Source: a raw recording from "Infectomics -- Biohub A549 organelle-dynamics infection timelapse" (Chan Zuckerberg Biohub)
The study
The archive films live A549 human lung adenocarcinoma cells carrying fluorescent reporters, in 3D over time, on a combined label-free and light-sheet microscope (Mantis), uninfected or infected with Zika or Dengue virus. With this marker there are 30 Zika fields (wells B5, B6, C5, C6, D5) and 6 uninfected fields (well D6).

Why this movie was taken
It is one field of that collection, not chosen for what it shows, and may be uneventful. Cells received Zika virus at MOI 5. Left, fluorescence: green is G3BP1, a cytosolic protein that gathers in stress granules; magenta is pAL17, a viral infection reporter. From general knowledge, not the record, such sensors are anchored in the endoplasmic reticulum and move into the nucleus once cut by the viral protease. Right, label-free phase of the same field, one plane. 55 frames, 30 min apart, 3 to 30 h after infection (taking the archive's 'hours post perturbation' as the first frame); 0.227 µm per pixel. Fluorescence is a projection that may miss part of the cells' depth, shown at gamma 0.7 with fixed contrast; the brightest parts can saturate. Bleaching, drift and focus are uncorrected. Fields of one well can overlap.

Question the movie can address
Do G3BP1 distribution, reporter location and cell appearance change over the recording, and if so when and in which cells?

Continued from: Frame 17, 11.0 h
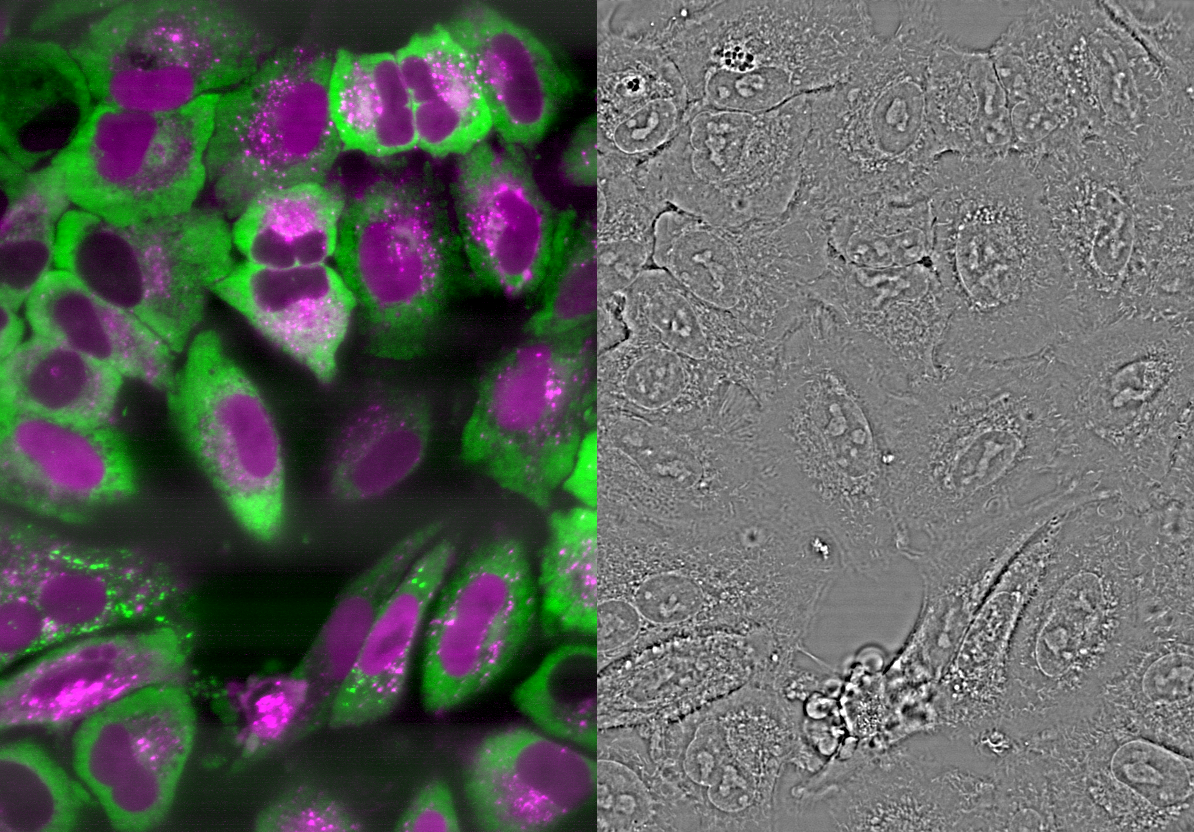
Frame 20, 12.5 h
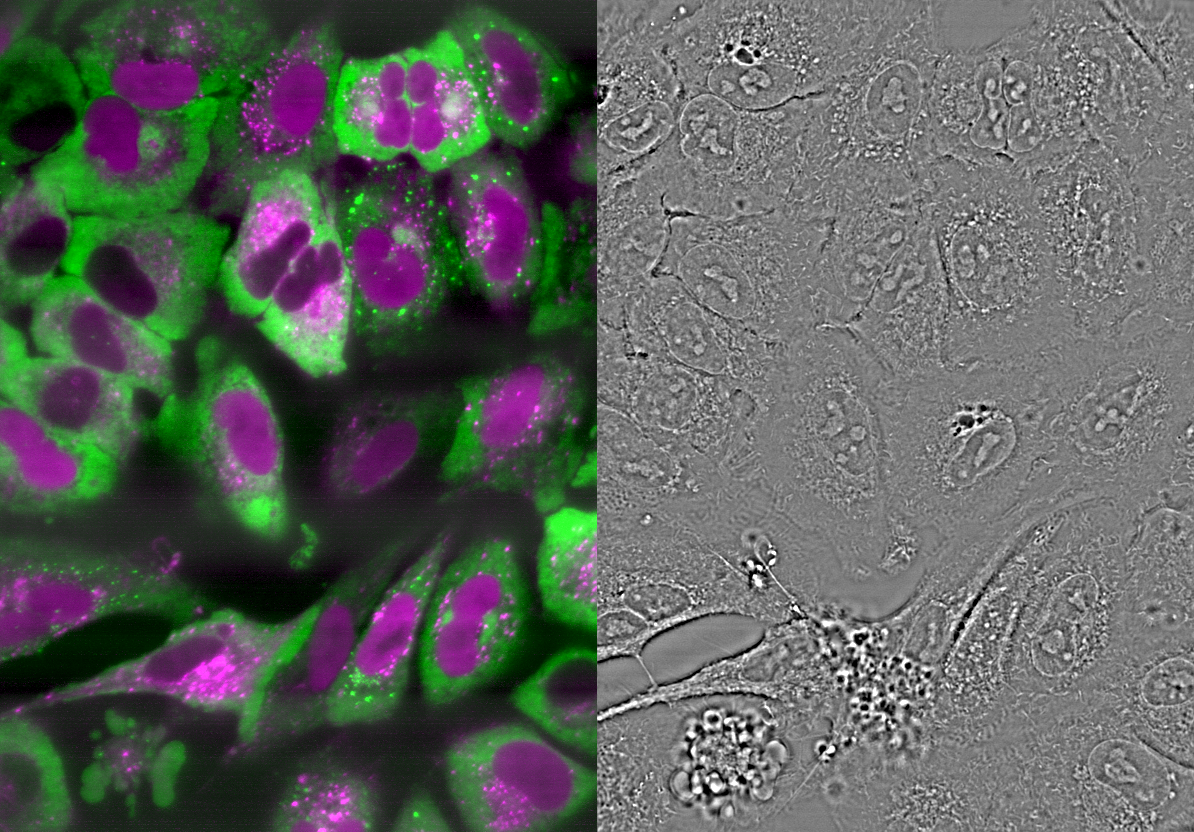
Stress granule assembly is spreading cell by cell, and in one cell it precedes death. The lobed-nucleus cell at lower left had smooth G3BP1 at 11.0 h and large granules by 11.5 h. By 12.0 h it held fewer granules plus a cluster beside its nucleus, and by 12.5 h it had broken into blebs that look apoptotic. Its nuclear pAL17 rose only slightly beforehand, so infection as the trigger is unproven; partial granule dissolution could reflect recovery or failing cell energetics.

Three neighbours at the upper right also form granules, one by 11.5 h and two more by 12.5 h. In the one beside the central pair, pAL17 had already shifted from perinuclear haze toward a brighter nucleus by about 10 h, so viral protease activity with dsRNA sensing is plausible there. In the broad left cytoplasm the granules shrink to small, round puncta while the diffuse pool stays low and nuclear pAL17 keeps rising. That argues against simple recovery. In A549 cells given dsRNA, RNase L activity converts or replaces stress granules with small round G3BP1 bodies (PMC7008361), a possible explanation here. The spindle cell keeps its granules.

A vesicle cluster has also appeared beside the nucleus of the dim central-right cell by 12.0 h.

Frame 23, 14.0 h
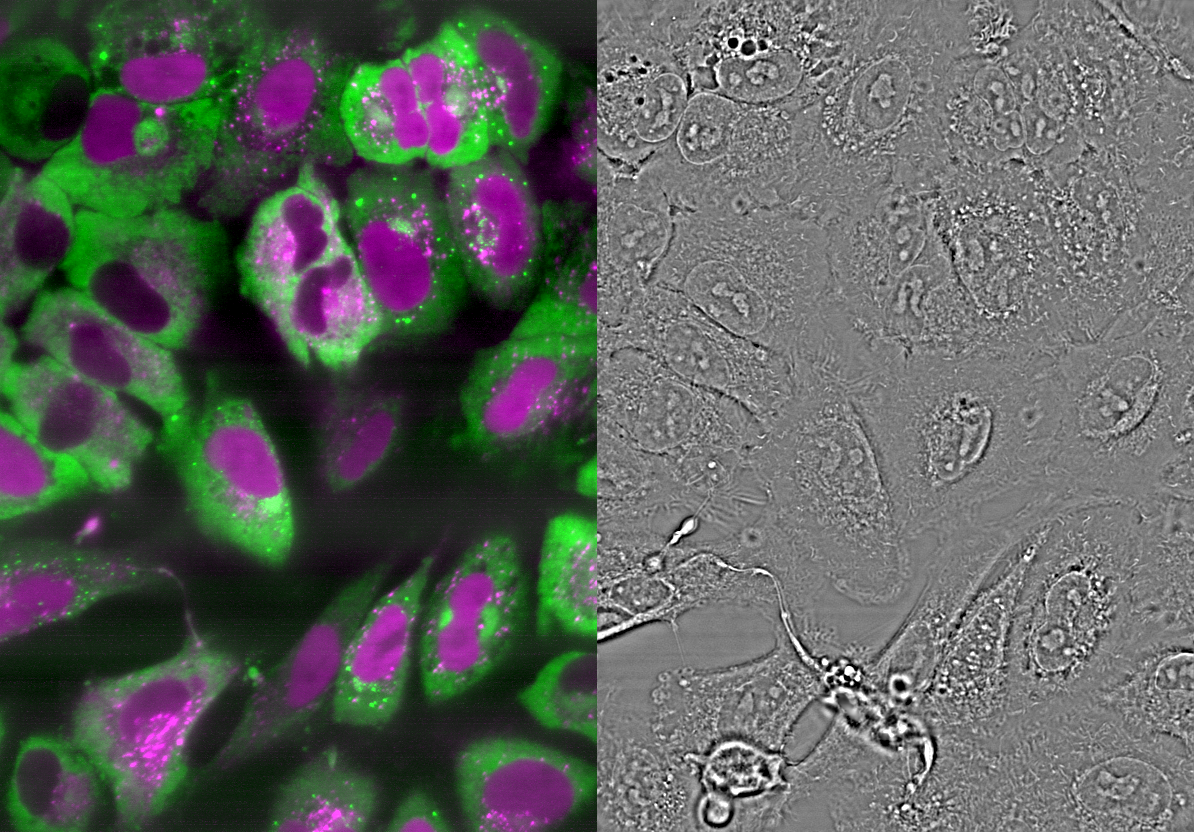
The granule burst in the cell beside the central pair is subsiding without death. It held many large granules at 12.5 h; within 30 minutes about half were gone, and by 14.0 h a reduced set of rounded puncta remains with a tight G3BP1 cluster at the indented side of its nucleus. Diffuse G3BP1 recovers somewhat, so translation may be partly resuming, although replacement of stress granules by RNase L-dependent bodies would also leave small puncta. The spindle cell keeps its condensates and the left cytoplasm its small ones. By now nuclear pAL17 has about doubled or more in many cells of the right half and upper middle, while the left cluster stays at baseline, so presumed infection is widespread but uneven.

The apoptotic body at lower left lost its G3BP1 between 13.0 and 13.5 h while its remains persisted in phase, probably because its membrane ruptured. The puncta-rich cell withdrew its long tail by 13.0 h and spread beneath it.

The dim central-right cell's vesicle cluster shrank to one by 13.0 h and is no longer distinct, favouring digestion or fusion over progressive vacuolation. In the upper left, vesicles instead spread as local G3BP1 condensates appear between them.

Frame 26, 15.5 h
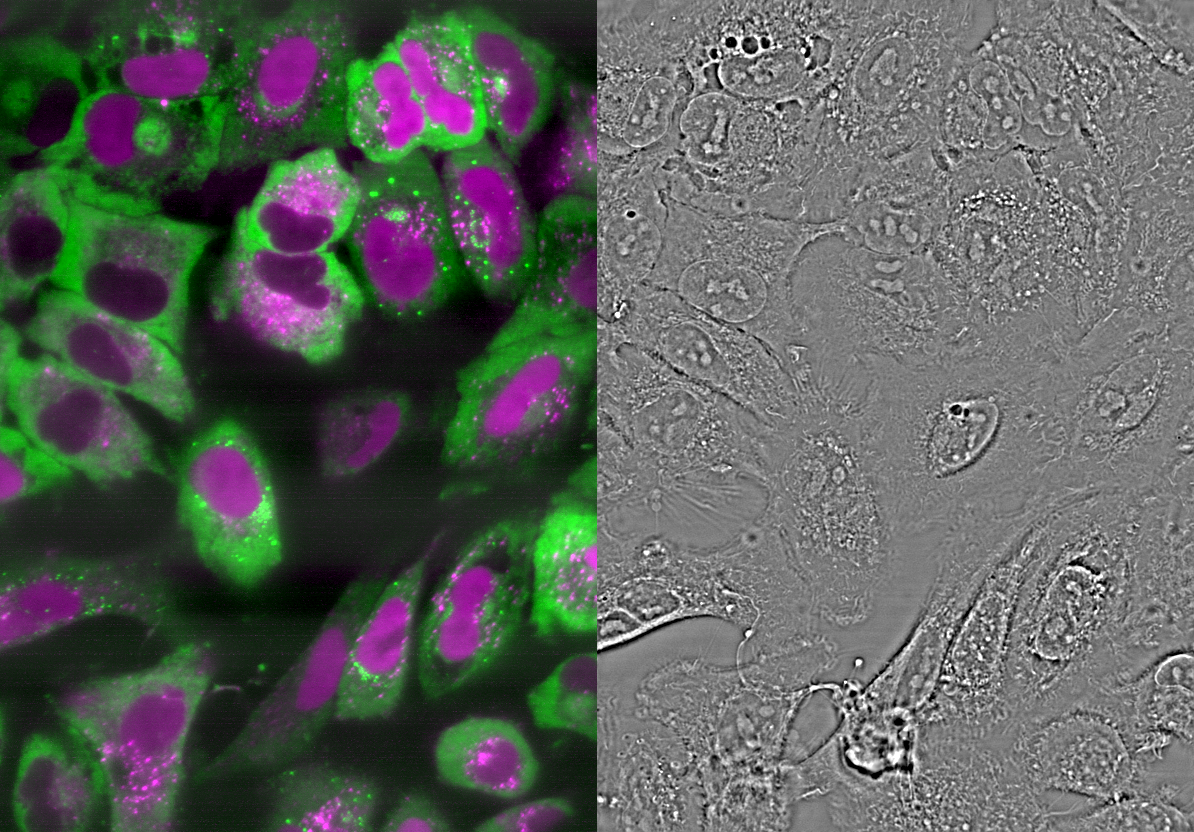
Stress granules are appearing in further cells with raised nuclear pAL17 as others persist. In the isolated cell right of the left cluster, G3BP1 condenses into peripheral granules as the margin draws in. The lobed-nucleus cell at lower right changes in sequence: at 14.0 h its G3BP1 was granule-free apart from two smooth bodies in the nuclear indentations, by 14.5 h clear, G3BP1-free spaces opened around the nucleus, outlined in phase, and from 15.0 h scattered granules formed. The spaces look like early vacuoles, though retraction of cytoplasm from the nucleus is possible. The rightmost cell of the upper-right trio gains puncta. Viral RNA sensing is plausible, but the central pair keeps smooth G3BP1 and dim nuclei, so responses remain cell-specific.

Division also continues. The lower-right cell loses nuclear pAL17 by 14.5 h, rounds by 15.0 h, and has apparently left two daughters by 15.5 h. pAL17 probably escaped as the nuclear envelope opened; the fully visible daughter has puncta by a dim nucleus, so mitosis can mask an earlier nuclear signal.

Two vacuoles reappear beside the dim central-right nucleus, weakening the idea that its vesicles had resolved. One apoptotic remnant disperses.

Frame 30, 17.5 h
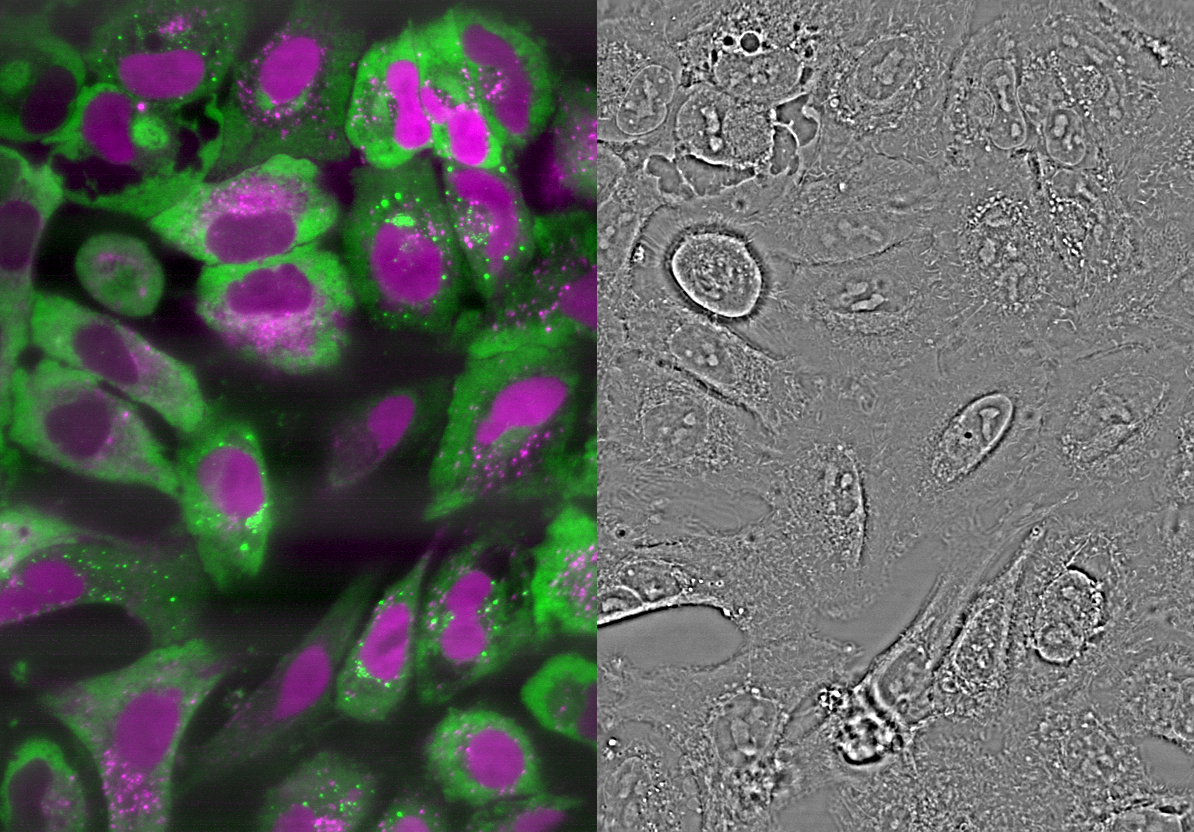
The lower-right daughter is re-importing pAL17, supporting the earlier idea that mitosis only masked its nuclear signal. Its nucleus, dim beside puncta at 15.5 h, fills by 16.0 h and stays bright. Such quick recovery probably reflects import of fragment cleaved before division, although fresh cleavage could contribute.

In the left cluster, a cell with dim nuclear pAL17 and smooth G3BP1 is probably entering mitosis. Its nucleus folds inward at 17.0 h; by 17.5 h the cell is round and refractile, and G3BP1 fills the former nuclear area. The central pair likewise stays granule-free, whereas the isolated cell and the cell beside the pair keep condensates with bright nuclei, so their stress persists.

Around the lower of the upper-left vesicle-bearing cells, G3BP1-free spaces enlarge, outlined in phase. Swelling vacuoles, as Zika can induce from ER, are plausible, but gaps from retraction remain possible. The dim central-right cell's vacuoles again shrink away by 17.5 h, favouring reversible vesicle turnover.

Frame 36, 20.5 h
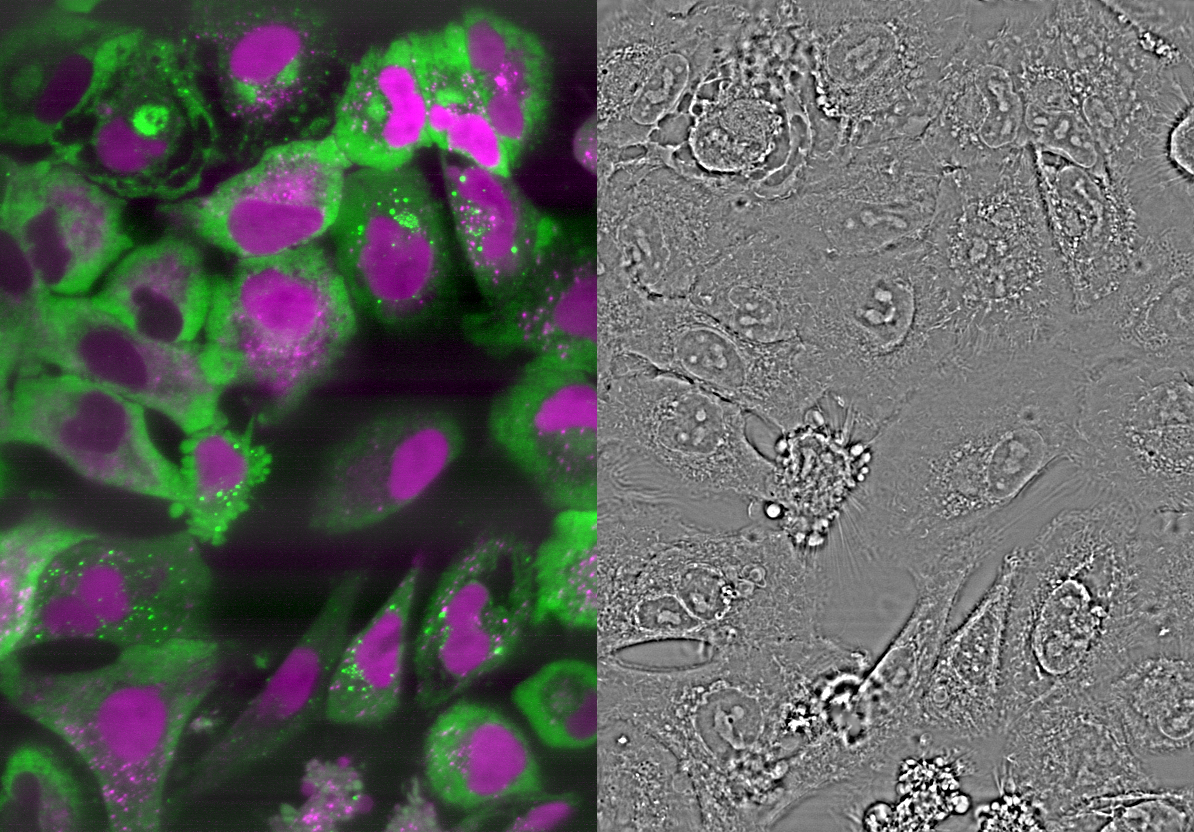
Cell death is now overtaking several virus-exposed cells, including some with stress granules. The isolated cell beside the left cluster kept its condensates and high nuclear pAL17 through 20.0 h, then within 30 minutes contracted onto retraction fibres and blebbed. G3BP1 still fills the blebs, so its membrane is probably not yet permeable. Apoptosis after persistent stress and viral protease activity is plausible, but neither is shown to be the cause. The upper vesicle-bearing cell blebs by 18.5 h, and two cells at the lower edge by 19.5 h; at least one of these had granules, and their remains have now lost most G3BP1.

The lower cell of the central pair gains nuclear pAL17 stepwise while its G3BP1 stays smooth, suggesting cleavage without a visible granule response; its partner's gain is weaker. The left-cluster mitosis is confirmed by two daughters at 18.0 h, which remain granule-free with dim nuclei. Around the surviving vesicle-bearing cell, G3BP1-poor spaces still leave thin cytoplasmic strands, and its juxtanuclear G3BP1 body brightens.

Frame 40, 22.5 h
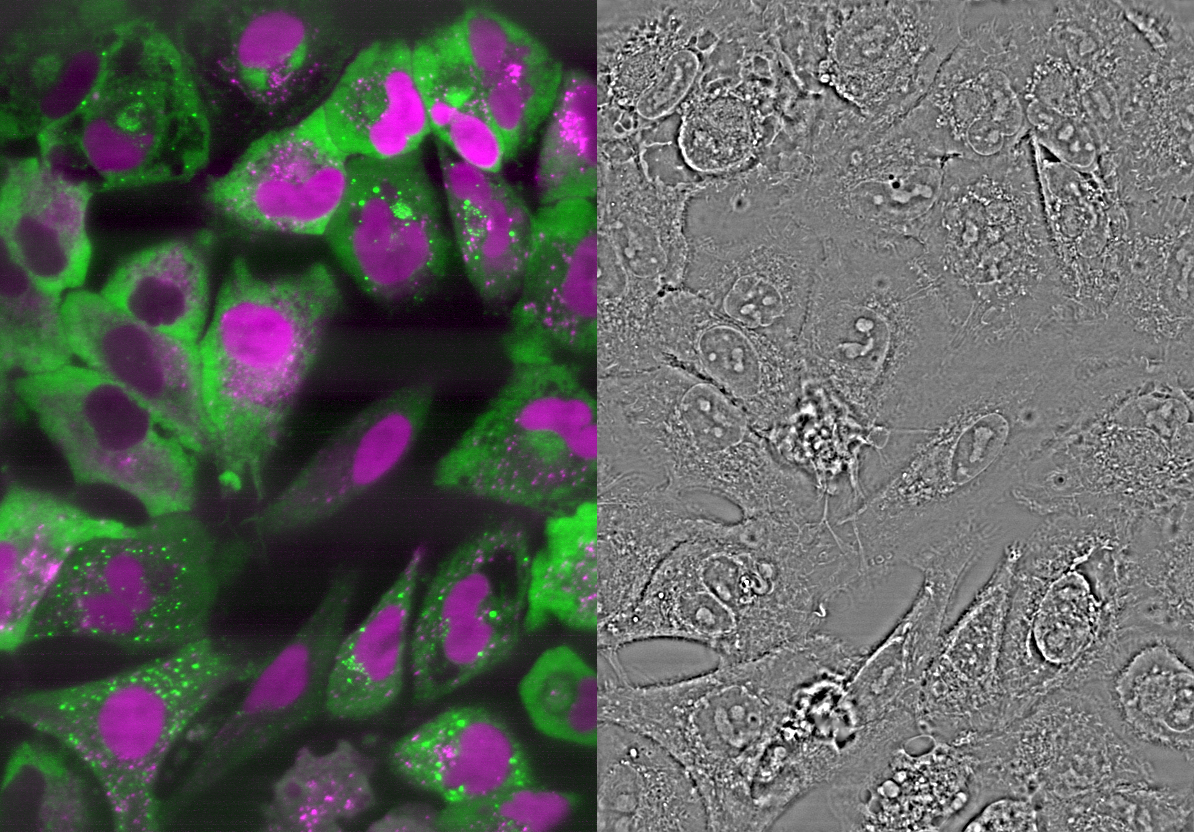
A new round of stress granule assembly begins in cells that already have high nuclear pAL17. The triangular lower-left cell keeps smooth G3BP1 through 21.5 h, then is full of granules by 22.0 h, so condensation takes no more than 30 minutes; its nuclear pAL17 had been climbing for about nine hours. The bright-nucleus cell at lower right condenses mainly by 21.5 h. Here translational arrest follows presumed reporter cleavage, consistent with viral RNA sensing, while left-cluster cells with dim nuclei stay smooth.

Both central-pair cells now show strong nuclear pAL17 without granules. The upper one's nucleus becomes indented around a puncta-rich zone. In other human cells, Zika gathers ER and Golgi into a compartment beside the nucleus (PMC13517270), which could press on it, but pAL17 does not mark those sites.

The dying isolated cell compacts by 21.0 h, then loses most G3BP1 and pAL17 by 22.0 h while its remnant persists in phase, probably through secondary membrane rupture. In the upper-left vesicle-bearing cell, the juxtanuclear G3BP1 body dims and some G3BP1-poor spaces fill, so vacuole swelling is not steady there.

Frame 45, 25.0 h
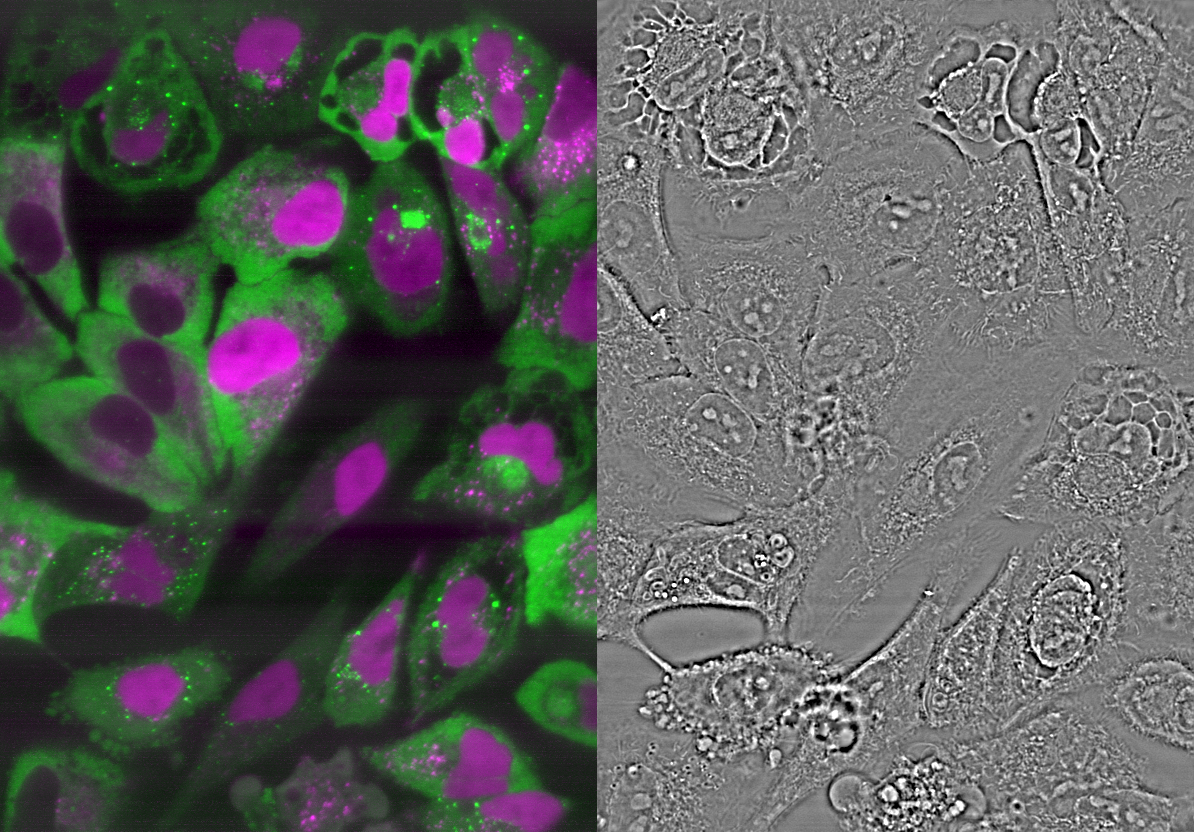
Several cells with high nuclear pAL17 are now filling with large vacuoles. In the upper-right pair with lobed nuclei, G3BP1-free spaces open at about 23.0 to 23.5 h and swell until only thin cytoplasmic walls remain, outlined in phase. The cell with a bean-shaped nucleus at the right edge follows from about 23.5 h, while G3BP1 gathers beside its nucleus. In other cell types Zika drives ER-derived vacuolation with paraptosis-like death (PMC9555206), which is plausible here, though neither marker identifies the vacuole membrane. The upper-left cells' honeycomb also spreads.

The cell beside the central pair consolidates G3BP1 into one compact juxtanuclear body as its small granules fade, probably by coalescence. The triangular lower-left cell loses most of its granules over about three hours while its nuclear pAL17 stays high. It then contracts and pushes out blebs along one margin by 25.0 h, with its nucleus still intact. This could be early apoptosis or a reversible contraction of the cortex.

The central pair stays unvacuolated, and its upper nucleus loses its indentation, so any compartment pressing on it was transient. Left-cluster cells remain dim-nucleated and smooth.

